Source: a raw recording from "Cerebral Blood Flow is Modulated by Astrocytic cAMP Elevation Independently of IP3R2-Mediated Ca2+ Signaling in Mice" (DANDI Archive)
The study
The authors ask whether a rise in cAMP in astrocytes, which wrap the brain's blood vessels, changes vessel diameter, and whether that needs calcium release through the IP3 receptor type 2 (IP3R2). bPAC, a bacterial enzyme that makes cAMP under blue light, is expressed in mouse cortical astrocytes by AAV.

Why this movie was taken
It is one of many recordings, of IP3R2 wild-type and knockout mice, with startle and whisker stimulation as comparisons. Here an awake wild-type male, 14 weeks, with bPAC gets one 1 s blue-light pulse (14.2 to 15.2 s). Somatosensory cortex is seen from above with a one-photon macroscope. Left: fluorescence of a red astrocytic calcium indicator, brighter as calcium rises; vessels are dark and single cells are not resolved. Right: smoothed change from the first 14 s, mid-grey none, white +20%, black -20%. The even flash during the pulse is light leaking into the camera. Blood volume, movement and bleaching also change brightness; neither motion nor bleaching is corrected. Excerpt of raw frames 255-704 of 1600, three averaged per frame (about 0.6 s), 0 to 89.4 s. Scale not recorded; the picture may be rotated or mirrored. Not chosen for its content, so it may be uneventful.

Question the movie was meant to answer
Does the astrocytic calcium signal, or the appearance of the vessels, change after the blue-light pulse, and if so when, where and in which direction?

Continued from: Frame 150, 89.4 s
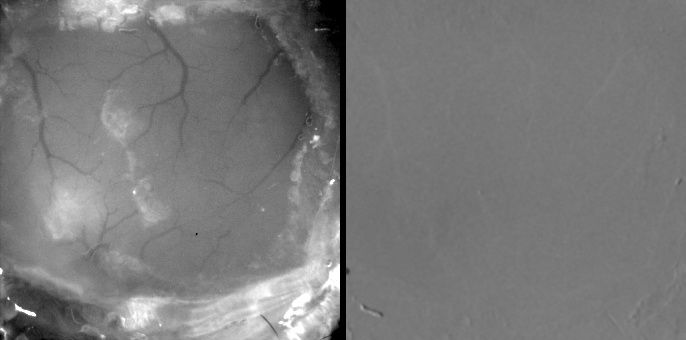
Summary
Astrocytes tile the cortex and wrap its vessels with endfeet. In this mouse, blue light makes bPAC produce cAMP inside them, while the indicator reports their pooled calcium. Before the pulse, the patchy side fell by 7 to 8 percent without a front (0 to 3.6 s), probably as a shared calcium elevation ended; a smaller, even swing near 10 s looks more like blood volume. During the pulse (14.4 to 15.0 s), added light masked calcium.

From 15.6 s, astrocytes on the patchy side probably raised calcium around the large bright patch. The rise built in the dark to about 20% near 16.8 s, then fell in place, lasting longest in two areas flanking the patch (18.6 s). The fall slowed near 20 s, with the flanks still 6 to 7 percent above their level just before the pulse at 21 to 23 s. A second rise in much the same pattern reached nearly 8% there at 26.4 s, and a tail of 2 to 3 percent lasted to about 41 s. Later the flanks lagged their surroundings by about a percent, but by 89.4 s they were close to their level just before the pulse. Large vessels showed weak changes in absorption but no visible change in width.

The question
The movie answers this partly. The astrocytic signal increases after the light, on the patchy side and strongest around the large bright patch: it is visible at 15.6 s, peaks near 16.8 s, has lost about two thirds to three quarters of its height by 22.2 s, and rises again at 26.4 s. A lasting decrease is not established. The later deficit (57.6 to 89.4 s) is mostly a shared drift, probably partly bleaching, and a baseline raised by the early elevation. The vessels darken faintly at 19.8 and 29.4 s and lighten faintly at 52.2 and 89.4 s. The average apparent width of the large vessels stays within about 2 percent, so neither dilation nor constriction is shown; finer arterioles are not resolved.

One trial cannot separate cAMP from arousal or blue-light effects on the indicator. A small shift of the brain and bone at 15.0 to 15.6 s suggests that the mouse moved just before the rise. In one IP3R2-knockout bPAC recording from the same study, the cortex also brightens after the pulse, to about half this height near the patch and also peaking near 16.8 s. The timing alone therefore does not show release through IP3R2; group comparisons are needed.

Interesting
First, the response formed a ring, with its flanks strong and the patch core weak (18.6 s). The spontaneous elevation before the light shared the broad gradient and the weak core, but not the excess in the flanks. Another recording from the same mouse shows the same difference before and after its pulse. This is the best hint of a light-driven local component, perhaps where bPAC is strong. I am confident of the pattern, not the cause. A bPAC-free control, two-photon imaging and histology for bPAC, indicator and reactive astrocytes would test it.

Second, calcium near the patch stayed raised after the peak and rose again at 26.4 s in the same tissue. Lingering cAMP could sustain or renew release, but movement-linked arousal is as likely: the brain shifted slightly at 24.6 to 25.2 s. Confidence is moderate in the pattern and low in the cause. Repeated pulses with a cAMP sensor and movement tracking would separate these.

Third, faint dark vessel traces followed both calcium peaks by about 3 s (19.8 and 29.4 s). Arousal may drive astrocytes first and blood volume next, whether or not bPAC is active. Later swings that were even across the cortex and moved with the vessels (50.4, 66 and 74.4 s) look like blood volume alone. Confidence is low, given two events and possible focus changes. Pupil and movement tracking with reflectance imaging across many spontaneous events would test this.

